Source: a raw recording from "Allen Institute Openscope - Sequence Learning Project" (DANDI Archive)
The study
Head-fixed mice on a running wheel passively watch three 2 s natural movie clips (A, B, C; greyscale close-ups of mice and their surroundings) while four visual cortical areas are imaged at two depths each. Random-order sessions come before and after training sessions with fixed A-B-C order.

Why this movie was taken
One of many recordings in the collection, not chosen for what it shows. Training session, repeats 434-444 of 500, 43 min in; one earlier training session on record. Awake female mouse, 146 days, Cux2-CreERT2;Camk2a-tTA;Ai93 (GCaMP6f in upper-layer excitatory neurons, brighter when a cell fires). Two-photon, anteromedial visual cortex (AM), one plane 173 µm deep. Left: fluorescence, fixed contrast. Right: same field as dF/F against each pixel's median in this clip, 0% black to +33% white; flickering speckle is noise. 142 frames, about 0.42 s apart (4 raw frames averaged), 0-59.32 s; 1.21 µm pixels. Motion-corrected by the authors, smoothed; brief events are blurred. Clips run back to back: A starts at -1.2 s, then every 6 s; B and C follow 2 and 4 s later. Running (3 s means): about 3-21 s (up to 38 cm/s), 24-33 s (up to 16), 51 s to end (up to 43); otherwise about 0.

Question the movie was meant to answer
Do AM neurons change activity during the repeated sequence, which ones and when, and is there any relation to clip or running?

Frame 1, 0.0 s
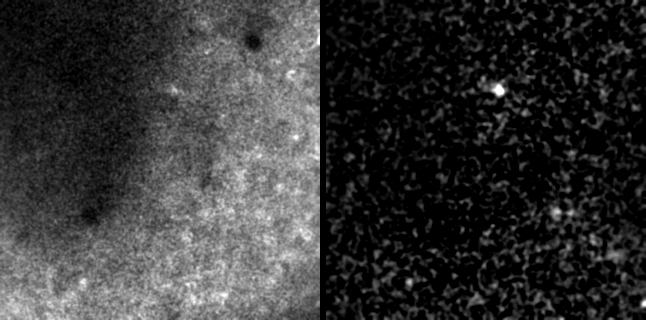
These are excitatory neurons of upper layer 2/3 in AM, a higher visual area that in other work handles visual motion and is affected by locomotion. Each spike lets calcium into the cell; GCaMP6f binds it and brightens, then decays over several tenths of a second, so a spot in the dF/F view reports recent firing, probably a burst, rather than single spikes. Neuropil, the mesh of labelled dendrites and axons, makes the diffuse glow between somata. The small round dark holes are probably vessels cut across, and the broad dim region is probably the shadow of a large surface vessel, where activity would be harder to detect.

The experiment asks whether cells follow the fixed A-B-C sequence, by now repeated hundreds of times, or follow the animal's running.

Now the mouse is still and clip A is 1.2 s in. Activity is sparse: one soma-sized spot at the edge of the shadowed region is strongly above its median, a weaker neighbouring pair glows deeper in the bright tissue, and a few fainter spots lie near the field's margins. Most of the population and the neuropil sit near baseline. The strong cell may be answering clip A, but one frame cannot separate that from spontaneous firing; recurrence every 6 s would.

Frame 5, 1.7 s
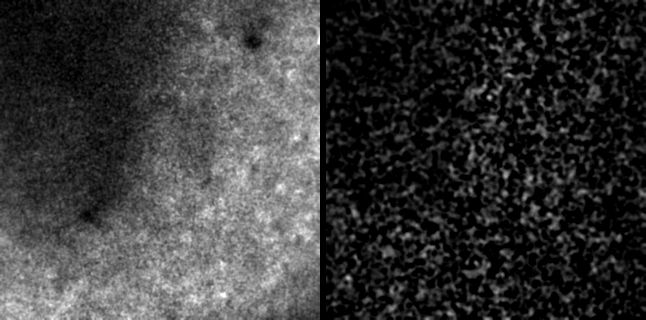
Different AM neurons fire in turn, each briefly, and then the somata fall nearly silent. The shadow-edge cell stays bright through 0.4 s, dims at 0.8 s and is almost gone by 1.3 s, so it probably fired over a longer stretch than the others. Late in clip A, at 0.4 s, two neighbouring cells beyond the end of the shadow brighten sharply; one had been faintly active at 0.0 s. Both have largely faded one frame later, as expected if a short burst stops and GCaMP6f releases its calcium.

Clip B begins at about 0.8 s. A short oblique streak at the very edge of the field is bright then, probably a process or a cell cut by the border. At 1.3 s a central cell and another near the margin light up, and both are silent by 1.7 s. These could be answers to successive movie features or spontaneous bursts; only repetition will tell. The mouse is still, so the margin neuron's burst here did not need running. Background fluorescence in the bright tissue edges up by about 1% at 1.7 s, as no single soma stands out, so any shared neuropil change is so far small.

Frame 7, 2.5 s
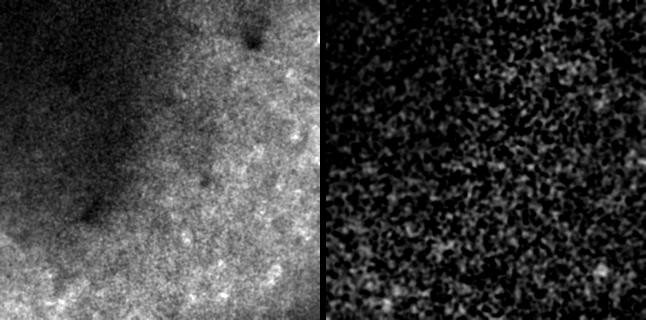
AM background brightens across the plane through clip B while few somata fire, and then a neuron or two become active near the clip's end. At 2.1 s almost no soma rises above the noise, apart from a weak streak at the field's edge that persists to 2.5 s. By 2.5 s, about 1.7 s into the clip, one soma far from the shadow has brightened clearly, and a weaker, diffuse patch appears beyond the shadow's end. The rise within one frame fits short bursts of firing that let calcium in.

The bright tissue as a whole is about 2% brighter at 2.5 s than at 1.3 s, having climbed over several frames. That could be shared activity in the neuropil, as its many axons and dendrites carry calcium together. The field has not slipped sideways or lost sharpness, so a focus change is not needed to explain it, though a slow optical change cannot be excluded.

The soma may respond to a late feature of clip B, or its burst may be spontaneous. Running starts near 3 s, and its 3 s averaging leaves the exact onset uncertain, so arousal just before running is a third possibility for both the cell and the background.

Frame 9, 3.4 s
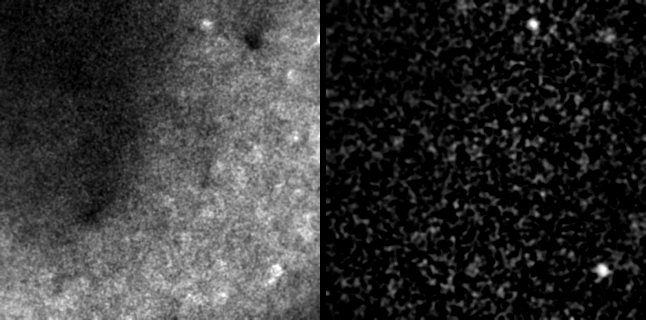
Two AM neurons are now strongly active while the background falls back. The cell far from the shadow that brightened late in clip B is still modestly active at 2.9 s, then climbs sharply by 3.4 s. Its firing therefore probably continued or resumed across the switch to clip C at about 2.8 s, which weakens the idea that it answers only a late feature of B.

A second neuron, between the shadow's edge and the nearby vessel, goes from undetectable to bright within one frame, about 0.6 s into clip C. That suits a fresh burst, perhaps driven by C's opening. But running also begins around now, so clip and locomotion cannot yet be separated.

The background drops at 2.9 s and again at 3.4 s, undoing its climb during B. These two cells therefore fire as the shared signal declines, so they are not riding on a broad gain in activity. It also means the earlier rise did not grow with running onset, which makes a simple locomotor cause for it less likely.

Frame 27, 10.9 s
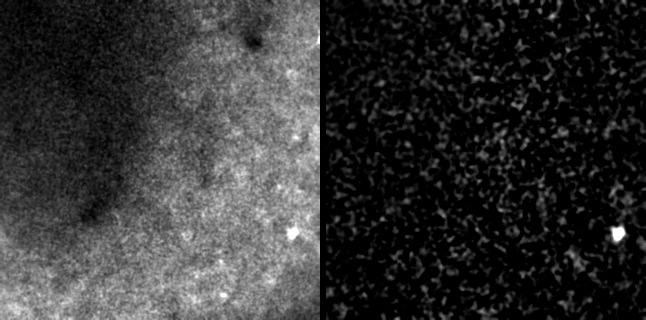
AM keeps firing sparsely and in turn while the mouse runs, with several cells handing over during clip C. At 9.7 to 10.1 s, about 1 s into C, a source between the shadow's edge and the nearby vessel brightens. It is centred about 6 µm to one side of the 3.4 s cell, so it is probably a neighbour or an overlapping process, and it is weak evidence for a repeated C response. A second soma beside it is active at 10.1 s, and a third, beyond the shadow's end, from 9.7 to 10.5 s.

Early in B, at 7.2 s, three separate spots brighten. The central one lies at the position of the 1.3 s cell and fires at almost the same delay, about 0.4 s into B, so it may have repeated. The strong shadow-edge cell of 0.0 s is not evident at 5.9 s, the matching phase of A, and the cell far from the shadow does not return at 8.4 or 9.7 s.

At 10.5 s, 1.7 s into C, the margin cell that fired at 1.3 s becomes intensely bright, and it is still so at 10.9 s. Clip A began only at 10.8 s, so its firing started during C. As running builds, the background falls to its lowest so far, at 5.0 and 8.0 s, arguing against a large, uniform locomotion gain here.

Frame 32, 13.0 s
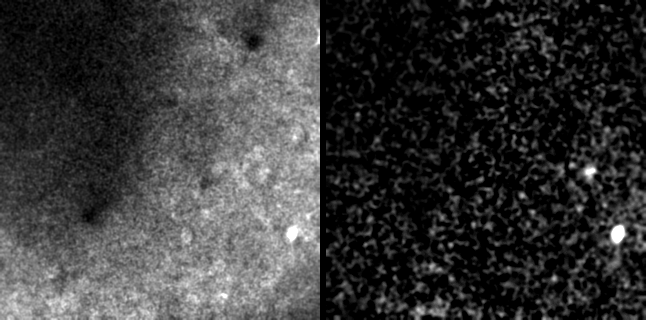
One AM neuron near the field margin fires in two separate episodes while the plane around it stays sparse. Its first signal is mostly gone by 11.4 s and at baseline by 11.8 s, so firing probably stopped soon after clip A began and GCaMP6f released its calcium. The cell brightens again at 12.6 s and is larger and stronger at 13.0 s, so firing probably continued or intensified as B began at 12.8 s.

Both episodes fall around clip switches, C to A and then A to B. A response to change is possible, but frame averaging blurs the onsets, and spontaneous bursting would look the same. The mouse runs throughout, so running alone does not explain the silent gap.

A second neuron nearby lights up only at 13.0 s, about 0.2 s into B, while a cell at the lower edge is briefly active at 11.4 and 12.2 s. Neuropil is at most slightly raised at the end, close to noise.

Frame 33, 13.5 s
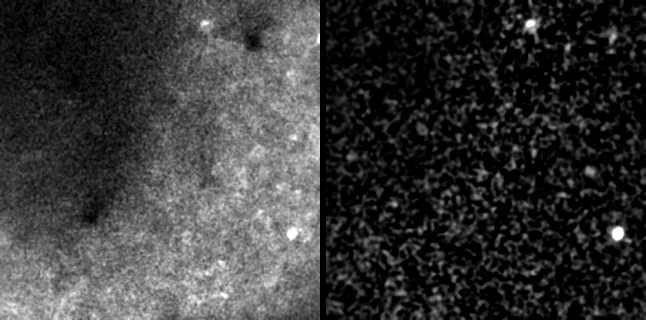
AM hands activity from one neuron to another while the margin cell keeps going. That cell is still at the top of the display range 0.7 s into clip B, so its calcium has stayed high across three frames. Its firing probably continued past the A-to-B switch, since its earlier episode near 11 s had mostly cleared within about a frame. The display limit hides whether it is now rising or starting to fall.

Its neighbour, lit at 13.0 s, has faded to a faint patch, as expected if a short burst ended and GCaMP6f released its calcium. A different neuron, between the shadow's edge and the nearby vessel, has brightened from baseline within one frame. It lies at the position of the cell that fired 0.6 s into C at 3.4 s and is probably the same neuron. It now fires at nearly the same delay into B, so it is not exclusive to C; it may respond to the opening of more than one clip.

The mouse is running, yet the neuropil shows no further shared rise over the last frame, so these are individual cells being recruited.

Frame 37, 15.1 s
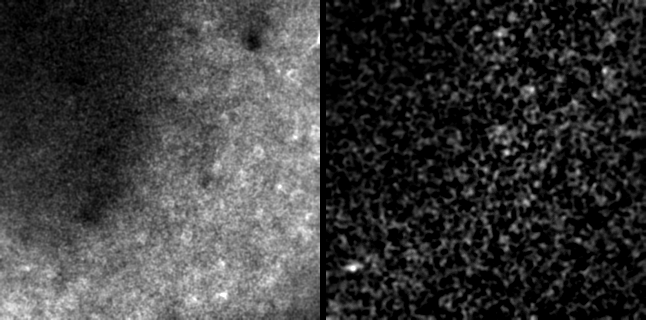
AM empties to near silence by late clip B, then shows a faint, broad brightening just after the switch to C. The margin cell is dimmer at 13.9 s and nearly undetectable by 14.3 s, so its firing probably stopped or dropped sharply soon after 13.5 s, leaving GCaMP6f to release its calcium. The cell between the shadow's edge and the vessel is gone by 13.9 s, which suits a short burst.

At 13.9 s a different soma fires briefly, while a blurred patch beyond the shadow's end lasts through 14.3 s; the patch may be a dendrite or a cell slightly out of focus. At 14.7 s almost nothing is active.

At 15.1 s, 0.3 s into C, a small new source appears beyond the shadow's end and the bright tissue as a whole rises by between 3 and 4% within one frame. The field keeps its position and sharpness, so this is more likely shared neuropil input than a focus shift, perhaps driven by the new clip. One occurrence cannot show that. The mouse was already running during the silence, so running alone does not explain the rise.

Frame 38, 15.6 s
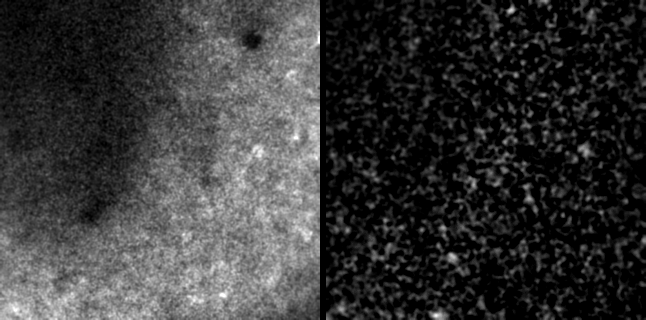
AM returns to near silence 0.8 s into clip C, and the cell between the shadow's edge and the nearby vessel does not answer this repeat. Its position shows no soma-sized rise at 15.1 or 15.6 s, either side of the 0.6 s delay at which it fired in the first C. With its firing at a similar delay into B at 13.5 s, this weakens a reliable C response, though cortical neurons often skip trials.

The small source beyond the shadow's end has vanished, so any burst there was short. Weak patches remain at the lower edge and over a bright soma deep in the bright tissue. The lower-edge one is clearest and is cut by the border; it may be the start of a burst.

The broad neuropil rise has almost fully subsided within one frame. So quick a return fits a brief shared input that stopped, with GCaMP6f releasing its calcium, better than a lasting change of state. The mouse is still running, again without broad activation.

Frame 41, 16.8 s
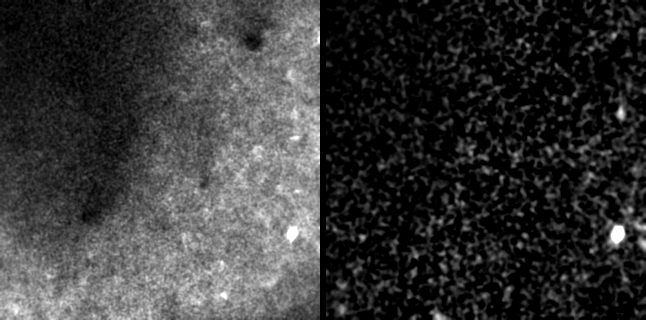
AM recruits a few neurons late in clip C, and the margin cell repeats its timing. This cell is already bright by 16.4 s, 1.6 s into C, and by 16.8 s, just as A starts, it is larger and beyond the display limit. Its firing therefore began before the switch and probably continued, so A cannot have triggered it. It lies at the same position as at 10.5 to 10.9 s, so the same neuron has returned one sequence later at almost the same phase. That would favour a late feature of C, or possibly anticipation of A, though two repeats cannot exclude chance.

Two lower-edge cells also fire at 16.0 to 16.4 s. The one beyond the shadow's end fades almost to baseline as A begins, as expected when a burst stops, while the other, cut by the border, is weaker but still active. Its signal began at 15.6 s, within C. Another margin cell, faint at 16.4 s, is clearer by 16.8 s. The cell near the vessel stays silent to the end of this repeat. Neuropil remains near its recent level during running, so these are individual cells being recruited, without a broad gain change.

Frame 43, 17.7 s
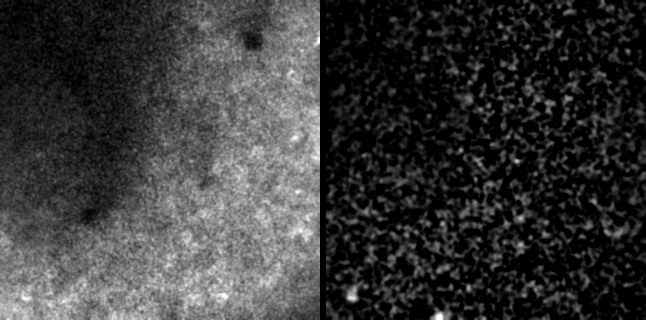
The margin cell stops firing early in clip A, and activity passes to a few neurons along the lower part of the plane. The margin cell is still beyond the display limit 0.4 s into A, though its bright area has shrunk, and is almost at baseline by 0.9 s. It has again gone quiet within about 1 s of A's onset, as it did one sequence earlier. That strengthens the match between repeats, but two cannot rule out chance. At 17.2 s a thin process leads away from its soma, probably its own dendrite carrying calcium, since it appears while the soma is strongly active and then disappears.

The other margin cell is gone by 17.2 s, so its burst was short. The lower-edge cell that fired in late C, weaker at 16.8 s, brightens again and persists to 17.7 s, so its firing straddles the C-to-A switch and was not started by A. A third lower cell is active only at 17.2 s, and another neuron, beyond the shadow's end, only at 17.7 s. Neuropil shows no sustained rise during running.

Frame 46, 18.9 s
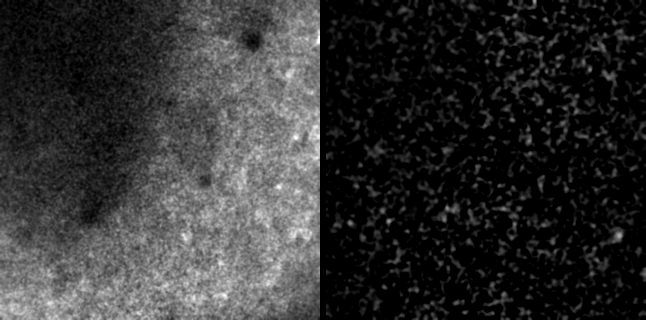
AM shuts down its lower-edge activity during late clip A, then the margin cell begins to fire again around the switch to B. The cell beyond the shadow's end is gone by 18.1 s, so its burst was short. The more persistent lower-edge cell dims at 18.1 s and is undetectable by 18.5 s, as expected when firing stops and GCaMP6f releases its calcium. A different soma lower in the bright tissue appears weakly at 18.5 s and is gone one frame later.

At 18.9 s, 0.1 s into B, the margin cell glows moderately; it is at the same position as in its earlier episodes. The frame averages about 0.4 s, so firing could have begun at the end of A or just after B appeared. Its second episode, one sequence earlier, also spanned the A-to-B switch but was already strong before it. The same cell now has signals near both the C-to-A and the A-to-B switch in two successive sequences. Neuropil does not rise, though the mouse is still running.

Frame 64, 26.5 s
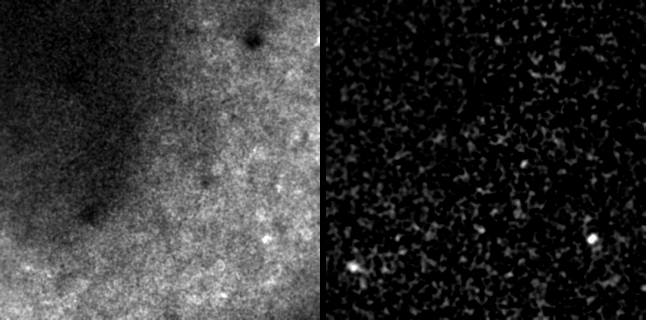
Two AM neurons repeat earlier timing in this stretch, the margin cell while the mouse runs and the cell near the vessel as it stops. The margin cell peaks strongly at 19.4 s, about 0.5 s into B, and has gone by 20.2 s, a second sequence with firing around the A-to-B switch. Several other somata fire briefly between 19.4 and 20.6 s.

At 21.0 s, 0.2 s into C, the cell between the shadow's edge and the nearby vessel is intensely bright, even in raw fluorescence. It stays so at 21.5 s and is silent by 21.9 s. It has now answered two of four C repeats early in the clip, here without sustained running. A lower-plane cell fires alongside it.

Nothing comparable comes from the margin cell at the next C-to-A or A-to-B switch, near 22.8 and 24.8 s. The mouse is still at the first of these and only slowly restarting by the second, unlike in its previous episodes with the sequence.

Only weak patches appear in A and most of B. By 26.5 s, 1.7 s into B, two cells are strongly active, one near the margin and one beyond the shadow's end. Both lie tens of micrometres from the pair seen at the same phase at 2.5 s, so they do not repeat it. Neuropil does not rise with renewed running.

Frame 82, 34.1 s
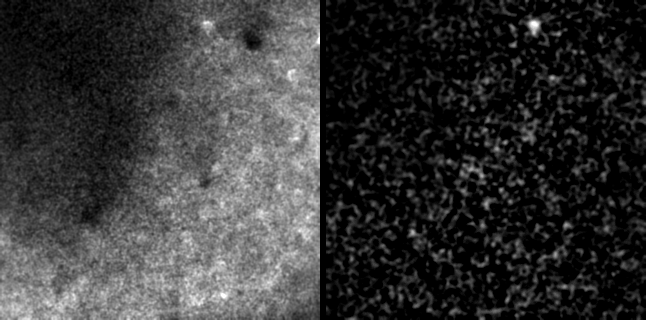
Two AM neurons carry the main events. The margin cell spans another pair of clip switches, and the cell near the vessel fires its strongest burst yet at the opening of C. The 26.5 s pair has gone by 27.8 s, when other cells glow moderately. The margin cell, at its earlier position, saturates at 28.6 and 29.0 s, across the C-to-A switch, and is off by 29.9 s. It returns more weakly at 30.7 to 31.1 s, across A-to-B. It has now fired at three of five C-to-A switches followed here, skipping the one in stillness and one during slow running, so running may permit the response without guaranteeing it.

The cell near the vessel glows weakly during A at 29.0 and 30.3 s and is absent early in the previous C. At 33.2 s, 0.3 s into the next C, it saturates and processes light up around its soma, probably its dendrites filling with calcium. It stays saturated at 33.7 s, and the 34.1 s signal is mostly its decay. It has answered three of six C repeats, at 0.2 to 0.6 s. Running was ending as it fired.

Background is slightly higher around 31.6 s, possibly neuropil activity, but the rise is small and does not follow running onset.

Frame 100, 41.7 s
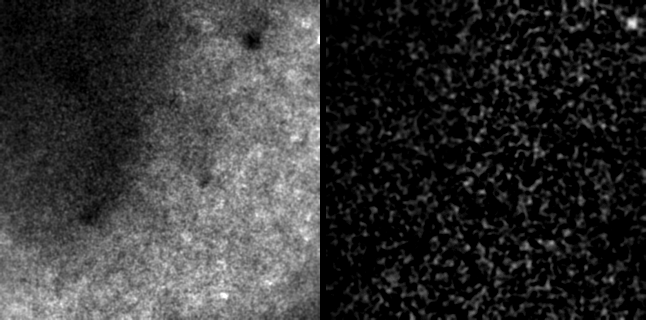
AM is nearly silent while the mouse stands still, apart from one strong burst that supports the clip C link. The cell between the shadow's edge and the nearby vessel has faded by 35.3 s and gives only a weak signal at 37.4 s, 0.5 s into B. At 39.1 s, 0.2 s into C, the same soma saturates the display and stands out in raw fluorescence; it is still bright at 39.5 s and off by 40.4 s. It has been active early in four of seven C repeats, in running and stillness. That makes a C preference more likely, though not exclusive given its activity in A and B. The peak is not too early for vision: signals need roughly 50 to 100 ms to reach central visual areas (PMC9450563), and each frame averages about 0.4 s.

The margin cell stays silent around the C-to-A switches near 34.8 and 40.9 s and the A-to-B switch between them, all in stillness, consistent with dependence on running but also with chance. By 41.7 s, 0.8 s into A, another neuron at the far margin is active.

The background fluctuates by a percent or two without any sustained trend.

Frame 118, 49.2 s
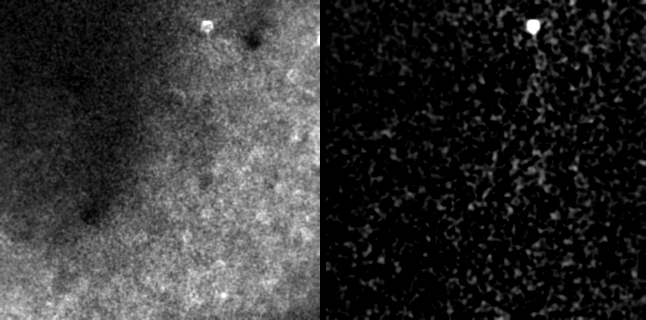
AM is mostly silent while the mouse stands still, but the cell near the vessel fires two strong bursts, neither in clip C. At 42.1 s, 1.2 s into A, the cell between the shadow's edge and the nearby vessel brightens sharply and is gone one frame later; a weaker lower-plane source accompanies it. The far-margin spot of 41.7 s has already faded by then, so that burst was short. No soma clearly responds 1.4 s into B, 0.6 s into C or 1.2 s into the next A.

At 49.2 s, 0.3 s into B, the same neuron near the vessel exceeds the display limit and stands out in raw fluorescence. No burst is seen in any frame of the C between these events, so it has answered four of eight C repeats. Its B burst has the same short delay as its C bursts, which fits a response to the opening of either clip, but the 42.1 s burst does not. Intermittent bursting on top of a clip preference would explain both. Running is again unnecessary.

At 46.7 s, just before A, a short streak appears at the field's edge where one lit at 0.8 s. It is probably a process or a cut-off cell. The margin cell stays silent around every switch. Neuropil shows no sustained shared rise.

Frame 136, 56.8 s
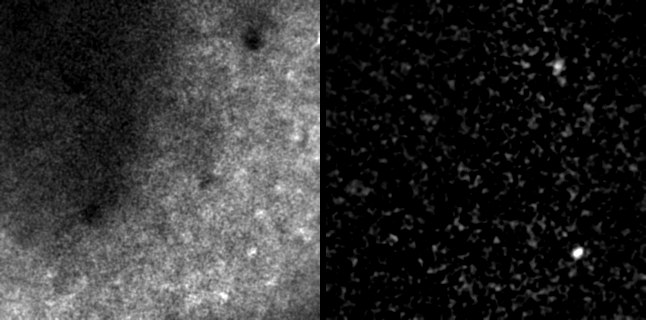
AM moves from near silence to renewed firing after running resumes near 51 s. The cell between the shadow's edge and the nearby vessel is still bright at 49.6 s, off by 50.1 s, and does not answer the clip C that starts at 50.9 s, so it has answered four of nine C repeats.

At 53.0 s, 0.1 s into A, three somata are active: the margin cell moderately, one deeper in the bright tissue and one at the lower edge, with a thin extension that is probably its dendrite. At 53.4 s several cells are bright at once, including the lower-edge cell that fired around 16 to 18 s; it is one of the busiest moments of the recording. All have faded by 54.3 s.

The margin cell then brightens again at 54.7 s, saturates at 55.1 s and dims at 55.5 s, so it again spans the A-to-B switch, at 54.9 s. With its episodes around 12.8, 18.9 and 30.9 s, and its silence around every switch while the mouse stood still, timing at clip switches during running gains support, though chance remains.

A different lower-plane cell is brightest at 56.4 s, late in B, and persists at 56.8 s as C starts. A weaker source below the vessel at 56.8 s is not the cell near the vessel. Neuropil shows no sustained rise.

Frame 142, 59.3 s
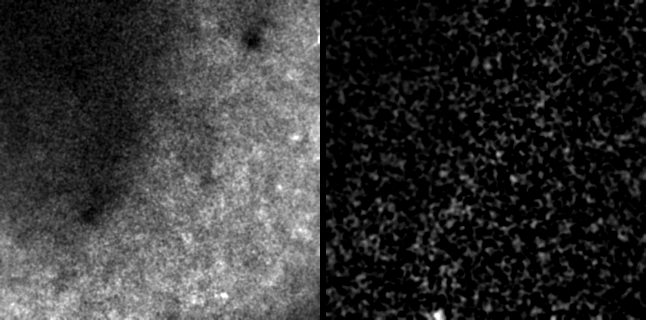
AM keeps firing sparsely and in turn to the end of the recording, and a new neuron, not the cell near the vessel, fires late in clip C. The lower-plane cell is off by 57.2 s, so its burst was short. At 58.5 s, 1.7 s into C, a soma saturates the display and shows as a bright ring in raw fluorescence, as cytoplasmic GCaMP6f around a nucleus would; it is off by 58.9 s. It lies about 28 µm from the cell that fired at 3.4, 21.0, 33.2 and 39.1 s, which stays silent throughout this C. That cell therefore answered four of ten C repeats, with peaks at 0.2 to 0.6 s, and two of ten B repeats strongly and early.

At 58.9 s, 0.1 s into A, the margin cell itself lights for one frame, another running-period firing at a C-to-A switch. By 59.3 s the lower-edge cell brightens again, cut by the border. It has fired both in C and early in A, so its timing does not mark the start of A. Background rises slightly around 57.6 to 58.1 s and settles, with no sustained running-related gain.

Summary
Excitatory layer 2/3 neurons in AM fire in brief, separate bursts. Calcium enters, GCaMP6f brightens, and the signal usually clears within one or two frames (0.4-0.8 s). Usually only a few somata were active at once, with near-silence between, as at 1.7, 14.7 and 45.4 s. The margin cell is one neuron, always at the same position. Its signals straddled the C-to-A switch (10.5-11.4, 16.4-17.2, 28.6-29.4 s, weakly 53.0 s, and 58.9 s) and the A-to-B switch (12.6-13.9, 18.9-19.4, 30.7-31.1 and 54.7-55.5 s). The neuron between the shadow's edge and the vessel burst early in C (3.4, 21.0, 33.2, 39.1 s), early in B (13.5, 49.2 s) and once in A (42.1 s). Sources at 9.7 and 58.5 s nearby are probably or clearly other cells. Firing was sparser in the still period from 33 to 50 s. Brief background rises of a few percent occurred (2.5, 15.1 s), none sustained with running.

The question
The movie answers this partly. AM neurons clearly change activity, individually and briefly. The near-vessel cell favours the openings of C and B: six of its seven strong bursts peak 0.2-0.7 s after a C or B onset, but it answers only four of ten C and two of ten B repeats. The margin cell depends on running: it was bright in about a quarter of frames with the mouse running and, apart from one burst at 1.3 s, in none while it was still. About twice as many somata were active per frame during running, a weak trend (the first 3 s, in stillness, were also busy), while mean background was unchanged. In other work AM cells go both ways with running, with a net decrease during visual stimulation (PMC8967903). Windows were chosen after seeing the data, so ten repeats in a fixed order remain suggestive.

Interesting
The margin cell fired at C-to-A and A-to-B switches during running, but hardly at B-to-C (only weak signals at 9.3 and 26.9 s), and skipped the switches at 4.8 and 24.8 s despite slow running. In a training session of this mouse a day earlier, a cell at the matching place was active in about half of running frames and almost none otherwise, and often around switches of every kind. Visual change may drive it only when locomotion permits, as locomotion strengthens visual speed tuning in AM (PMC12796763). Confidence is moderate for running, low to moderate for switches. Its trace over all 500 repeats, split by running, would test this.

The near-vessel cell also seems to respond to clip content without the sequence. In a random-order session five days before, with the mouse still, a cell at the matching place fired early in 8 of 11 B clips, 3 of 8 C clips and none of 5 A clips. So early visual drive, not learned order, is the simpler account. Whether its balance shifted from B toward C with training is a guess. Matching the cell across sessions with spike inference would test it.

A lower-edge source recurs at 15.6-18.1, 27.8, 53.4 and 59.3 s, in late and mid C as well as early A, so it does not mark the start of the sequence. It is cut by the border, which limits confidence.

